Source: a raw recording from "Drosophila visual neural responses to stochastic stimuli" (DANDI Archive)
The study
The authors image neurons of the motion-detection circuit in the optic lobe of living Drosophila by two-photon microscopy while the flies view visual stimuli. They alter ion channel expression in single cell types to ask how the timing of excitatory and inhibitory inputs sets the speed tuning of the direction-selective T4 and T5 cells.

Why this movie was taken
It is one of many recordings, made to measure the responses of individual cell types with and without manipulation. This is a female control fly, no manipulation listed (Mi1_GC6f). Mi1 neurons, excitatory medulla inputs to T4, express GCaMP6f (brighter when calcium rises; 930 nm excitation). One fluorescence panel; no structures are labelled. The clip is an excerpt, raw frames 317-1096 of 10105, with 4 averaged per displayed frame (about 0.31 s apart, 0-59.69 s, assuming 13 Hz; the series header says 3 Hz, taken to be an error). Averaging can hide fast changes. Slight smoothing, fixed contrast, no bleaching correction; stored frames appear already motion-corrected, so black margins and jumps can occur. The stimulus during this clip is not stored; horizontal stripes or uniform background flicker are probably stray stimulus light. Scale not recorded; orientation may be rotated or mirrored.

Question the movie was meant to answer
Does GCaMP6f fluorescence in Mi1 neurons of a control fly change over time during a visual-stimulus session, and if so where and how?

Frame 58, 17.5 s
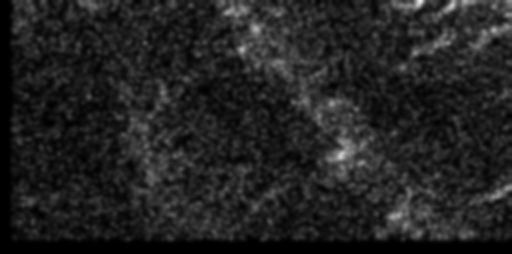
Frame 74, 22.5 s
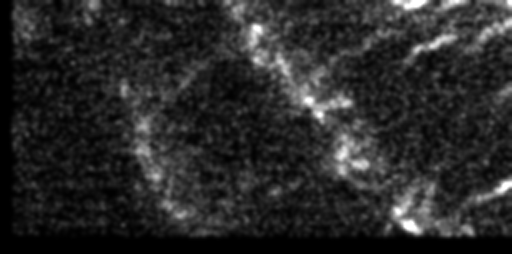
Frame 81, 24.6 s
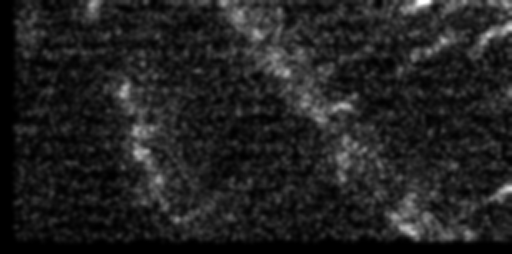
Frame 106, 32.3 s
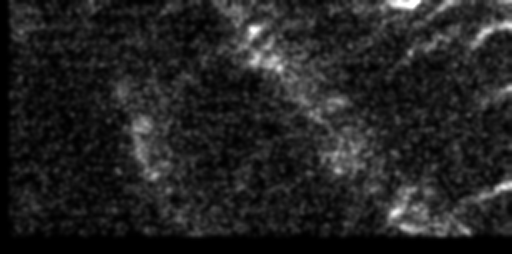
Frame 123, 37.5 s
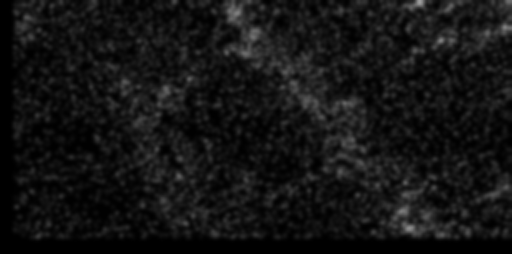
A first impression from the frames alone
Mi1 arbors are brighter in steady, striped background blocks than in swinging-light blocks. Seen: from 22 s the arbors rise as the background steadies (about 22, 32, 42 and 52 s) and drop near the ends of those blocks. The notes measured about 2.4-fold in the mid-band, 1.8-fold in the curved band and 1.4-fold in the clump. The low state lasts through individual bright frames, so stray light cannot make it. Established: Mi1 is an ON cell and might be expected to respond well to slow, large luminance swings. Inference: the steady blocks may hide light variation faster than a displayed frame, which Mi1 rectifies and sums, or the swinging blocks may suppress Mi1 through adaptation or surround inhibition. The comparison in my summary found the opposite sign in other recordings, so this is not simply a fixed property of Mi1. Stimulus-timed brain movement remains a strong rival because the side fibres rise too.

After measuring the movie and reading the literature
Fly visual neurons dim during flickering light
In one control fly, visual neurons expected to respond to brightening were about one and a half to two times as bright in steady light as in flickering light in four of five cycles, the opposite of three of the four other flies whose light schedule could be read.

Three needed tests could not be run: the stimulus log, a calcium-insensitive marker and the unaveraged full session are missing. What follows is one fly and five cycles.

Mi1 cells carry brightening signals towards the motion detectors, so one expects more Mi1 calcium when light fluctuates than when it is constant. Here the reverse happens in four of five cycles. Gap light alternates between 5 s steady and 5 s swinging blocks. From 22 s, fluorescence is higher in every steady block: pooled 2.12-fold in the mid-band, 1.79 in the curved band, 1.56 in the clump, and in 19 of 19 band patches. The first steady block shows almost no difference (1.18, 1.03), so this is not a fixed response to steady light.

It is not stray light: at matched gap brightness the mid-band is 262 against 124. Frames matched for in-plane shift give 266 against 133. Clipping and saturation are negligible. Averaging four frames blurs but should not double a regional mean (inference); it does hide fast changes. The excerpt starts early in the session and holds few cycles, so a transient start-of-session state could produce the pattern.

Steady blocks here and in four other movies carry a stripe line near 13.7 cycles per image, roughly 180 Hz, on a 10 s cycle. I infer constant projector grey between flicker epochs. The same line accompanies dimmer arbors in three of four other readable flies (0.71-0.75; the fourth 0.92), so hidden fast light summed by Mi1 is not supported. Suppression by flicker, through inhibition or adaptation, remains possible but untested. C2 feedback shapes Mi1 gain (PMC13211874), but does not explain why other flies show the opposite sign. Dim arbors partly follow the flicker, though the clump and one side fibre fail at the next frame and the tests are uncorrected.

The main rival is focus. Side fibres rise too, and two spots on a curved fibre reverse in five of five pairs, about 110 against 210 for the first. Against focus, the noise-corrected fine pattern is nearly the same between states (0.93) as within them (0.94-0.99), and spot and arbor fluctuations are independent within blocks. The slight loss of similarity still fits some focal shift. The spots might instead be a different cell; they were also brighter in flash-dark periods.

Status: observation confirmed, from the second cycle on; interpretation partly supported; zero of four readable movies repeat the sign; cause open. The source paper could not be opened. It is a curiosity to check against the log, not an established effect.

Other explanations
1. Stimulus-locked focal (z) movement, about 0.22, not excluded. For: the reversed spots could be a fibre entering focus as others leave; side fibres rise too; noise-corrected patterns are slightly less alike between states (0.93) than within (0.94-0.99) (uncorrected). Against: that gap is small while brightness doubles; the first steady block resembles later steady (0.90-0.93) and flicker blocks (0.92-0.94) equally; the spots flip in the first pair when the arbors hardly do; within blocks, spot A and arbor residuals are uncorrelated (r about 0.0).
2. Fast hidden light variation summed by Mi1 (first reader), about 0.03. The only fast structure seen is the stripe line, and it accompanies dimmer arbors in 3 of 4 other readable flies. Slower variation cancelling within 4-frame averages is untestable.
3. Stray-light leakage, clipping or averaging, below 0.03: gap matching; under 0.3% of gap pixels at the display floor and under 0.1% of pixels saturated in any block.
4. Drifting gratings in the steady blocks instead of grey, about 0.15 within the calcium account. This clip is early in its session (raw frame 317), the others later; the shared 10 s cycle and stripe line argue against it.
5. Behavioural state coupled to the stimulus: possible, untested.

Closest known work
Nearest opened: PMC13211874. Mi1 GCaMP6f responds to full-field ON flashes with a transient then plateau; GABAergic C2 feeds back to Mi1 and shapes its gain and timing. Same: control Mi1, GCaMP6f, an inhibitory route. Left as new: a lower block-mean during flicker than at constant light in one fly, and opposite signs between flies.
PMC7069908 (opened in passages): review; Mi1 is band-pass, its response decaying to baseline. Predicts low activity at constant grey, as in three other flies here, not the inversion.
PMC8891015 (opened in passages): Mi1 voltage positively correlated with luminance, white-noise receptive fields; no grey-versus-noise block comparison in the passages read.
PMC8371135 (opened in passages): centre-surround and octopamine-agonist effects in Tm9, a different cell.
Not available: PMC7003801 and PMC4243710, leads from memory.

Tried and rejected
Stray light: gap-matched comparison. In-plane motion: margins, registration, regression, matched frames. Display clipping and saturation: negligible. Off-screen-column account: flash map versus block map r near zero, no support. Focus: spot-arbor residual correlation near zero and noise-corrected pattern similarity weaken it but do not remove it. o3 as a replicate: its 1.37 ratio used a weak schedule fit (r 0.36), its gap is contaminated by fluorescence (dark-corner light vs arbor r 0.62), and a dark corner gave line phase 0.25 s against arbor phase 1.75 s, so not counted. First registration script failed. Ten searches found no direct report; an eleventh was refused.

